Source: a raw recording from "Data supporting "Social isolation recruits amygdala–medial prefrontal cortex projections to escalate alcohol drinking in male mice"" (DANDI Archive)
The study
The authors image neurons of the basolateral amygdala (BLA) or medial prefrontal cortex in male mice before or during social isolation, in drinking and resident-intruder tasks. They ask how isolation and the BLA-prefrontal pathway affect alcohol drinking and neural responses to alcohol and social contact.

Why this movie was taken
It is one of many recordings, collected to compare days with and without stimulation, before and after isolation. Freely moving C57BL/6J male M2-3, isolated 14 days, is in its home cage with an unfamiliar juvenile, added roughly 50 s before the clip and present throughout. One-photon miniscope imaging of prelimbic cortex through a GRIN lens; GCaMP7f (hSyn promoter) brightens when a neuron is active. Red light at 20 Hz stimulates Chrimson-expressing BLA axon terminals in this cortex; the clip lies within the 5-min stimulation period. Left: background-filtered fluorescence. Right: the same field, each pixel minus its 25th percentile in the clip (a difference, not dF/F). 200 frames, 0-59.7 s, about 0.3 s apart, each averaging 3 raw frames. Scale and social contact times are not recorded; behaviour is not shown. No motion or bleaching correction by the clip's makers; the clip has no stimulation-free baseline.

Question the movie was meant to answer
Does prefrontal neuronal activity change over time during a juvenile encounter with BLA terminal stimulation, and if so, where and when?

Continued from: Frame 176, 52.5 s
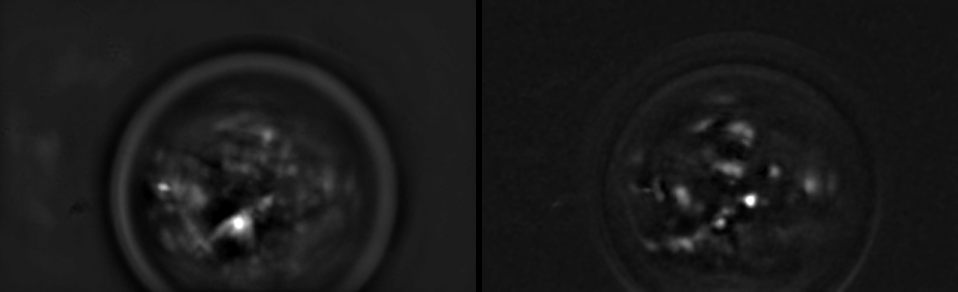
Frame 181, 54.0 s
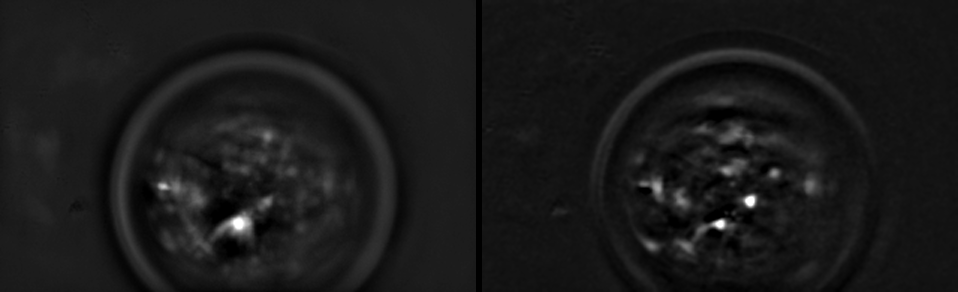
The left cell of the pair below the pyramidal-like neuron sustains its second bout: its soma stays compact and still gains through 54.0 s, even as the tissue shifts at 53.7 s. Spikes are therefore probably still arriving.

A soma near the left edge is joining in. It is a faint sliver at 52.5 s and brightens step by step through 53.4 s while the lens rim changes little, which favours calcium entry. Its further jump at 53.7 s, with a sideways spur and dark partner, is at least partly displacement. Its neighbour toward the field centre breaks up with the shift.

The left cell of the lower pair is also brightening before the shift, so its activity is probably real, and only its sudden extra step at 53.7 s is likely mechanical. The branching streak below it peaks near 53.1 s and then begins to fade, again before the rim moves, so it behaves more like a calcium signal than an edge artefact. The upper cluster's fragmentation coincides with the shift and shows no inhibition. Activity remains cell-specific under continuing BLA drive.

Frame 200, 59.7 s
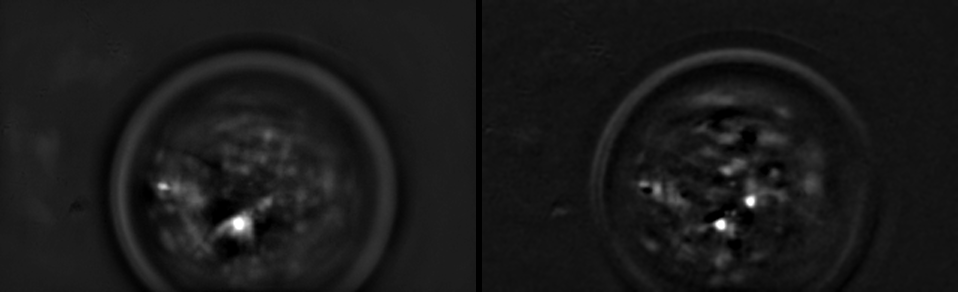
Two neighbouring neurons now carry most of the excess activity while others wind down. The left cell of the pair below the pyramidal-like neuron crests near 56.4 s and then loses about a quarter of its signal, so its second bout is probably sustained and only starting to taper. The other is the left cell of the lower pair, at the same site that was bright when the clip opened. It becomes a compact soma by 55.8 s and stays very bright whether the lens rim nearly vanishes or shifts strongly, so real calcium entry is likely, although its position on a bright edge makes its amplitude uncertain. The streak below it fades smoothly, like a clearing calcium signal.

The two left-side somata and the pyramidal-like soma itself, now small and round, dim over seconds, consistent with tapering firing. In the upper cluster, a soma-sized patch falls steadily below its usual level from 55.8 s; this could be a neuron going quiet through adaptation or inhibition, but focus drift remains possible. In the last half second, signal with faint branches appears beside the left pair cell, reaching the site of the line-bearing right-side neuron. It is absent in earlier frames with a similar rim shift, so a new bout may be starting. Continuing BLA drive still coincides with cell-specific, staggered activity, without separating its contribution from the juvenile's.

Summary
BLA terminals driven at 20 Hz should release glutamate onto prelimbic pyramidal cells and also recruit inhibitory interneurons [PMC4804386], while the juvenile adds social input. GCaMP7f reports the resulting calcium. Activity stayed sparse and passed between cells in bouts that rose within about 0.5-3 s and mostly decayed over 2-12 s. The upper cluster strengthened to about 12.3 s, then its three somata dimmed together. The teardrop-shaped soma fired early; a different soma nearer the left edge fired at 16-18.6 s, and a neighbour just below the teardrop peaked near 26.1 s. Right-side neurons fired in turn, one of them twice (17.4 and 24 s). From 30.9 s a pyramidal-like cell brightened along with a long process, probably its apical dendrite, which was largely lost by 50 s. Its neighbours joined from about 35 s, and several cells surged together at 37.5-39 s. Two cells, the left one of the lower pair and one below the pyramidal-like cell, dominated the end. Tapering may reflect adaptation, local inhibition or slow calcium clearance. Tissue shifts of a few percent of a soma's width explain streaky changes beside the brightest edges, but not most soma-sized signals.

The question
Partly answered. Prefrontal activity does change over time, in specific cells rather than across the field: the upper cluster (11.4 s), the right-side pair (24.0 s), the pyramidal-like neuron (36.3 s), a group of cells (39 s) and two lower cells (59.7 s). The best evidence is signals that rise smoothly through rim reversals or when the rim is quiet (27.6-28.5 s). The rim looks alike at 36.3 and 59.7 s, yet different cells are bright, so lateral displacement alone cannot explain the pattern. Most insecure are the fast changes in the left cell of the lower pair and beside the left-edge dark patch, which track the rim. The movie cannot attribute activity to BLA stimulation or to the juvenile, because both were present throughout and contacts were not recorded. Sparse, staggered bouts with similarly slow decays also appear in this mouse's clip from a day without stimulation, so that pattern does not require the light.

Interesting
1. The pyramidal-like cell's long process brightened with its soma (32.7-34.8 s), and a process on the same track lit up with the same soma on the day without stimulation, so it is very probably a dendrite. During the late decline the stalk lost most of its signal by 48 s while the soma kept over a third. Spikes may invade the dendrite less as a bout ends, or thin dendrite may clear calcium faster. Test: two-photon imaging of sparsely labelled cells with motion correction.

2. Neighbours diverged under the same 20 Hz train: below the pyramidal-like cell, both somata peaked near 39 s, but the left rebounded from 48.6 s while the right kept fading. They may differ in BLA input or inhibition. Fairly sure of the divergence, unsure of the cause. Test: compare trials with and without light, identify interneurons, and map BLA inputs in slices.

3. At 37.5-39 s several separated cells rose together, the largest joint rise of the clip and larger than expected if their timing were independent. This hints at shared input, with moderate confidence from one event; the number of cells rising was not itself unusual. A smaller pair of somata peaked together near 26.1 s. Test: motion-corrected traces, shuffled correlations over the full session, and synchronised behaviour video.

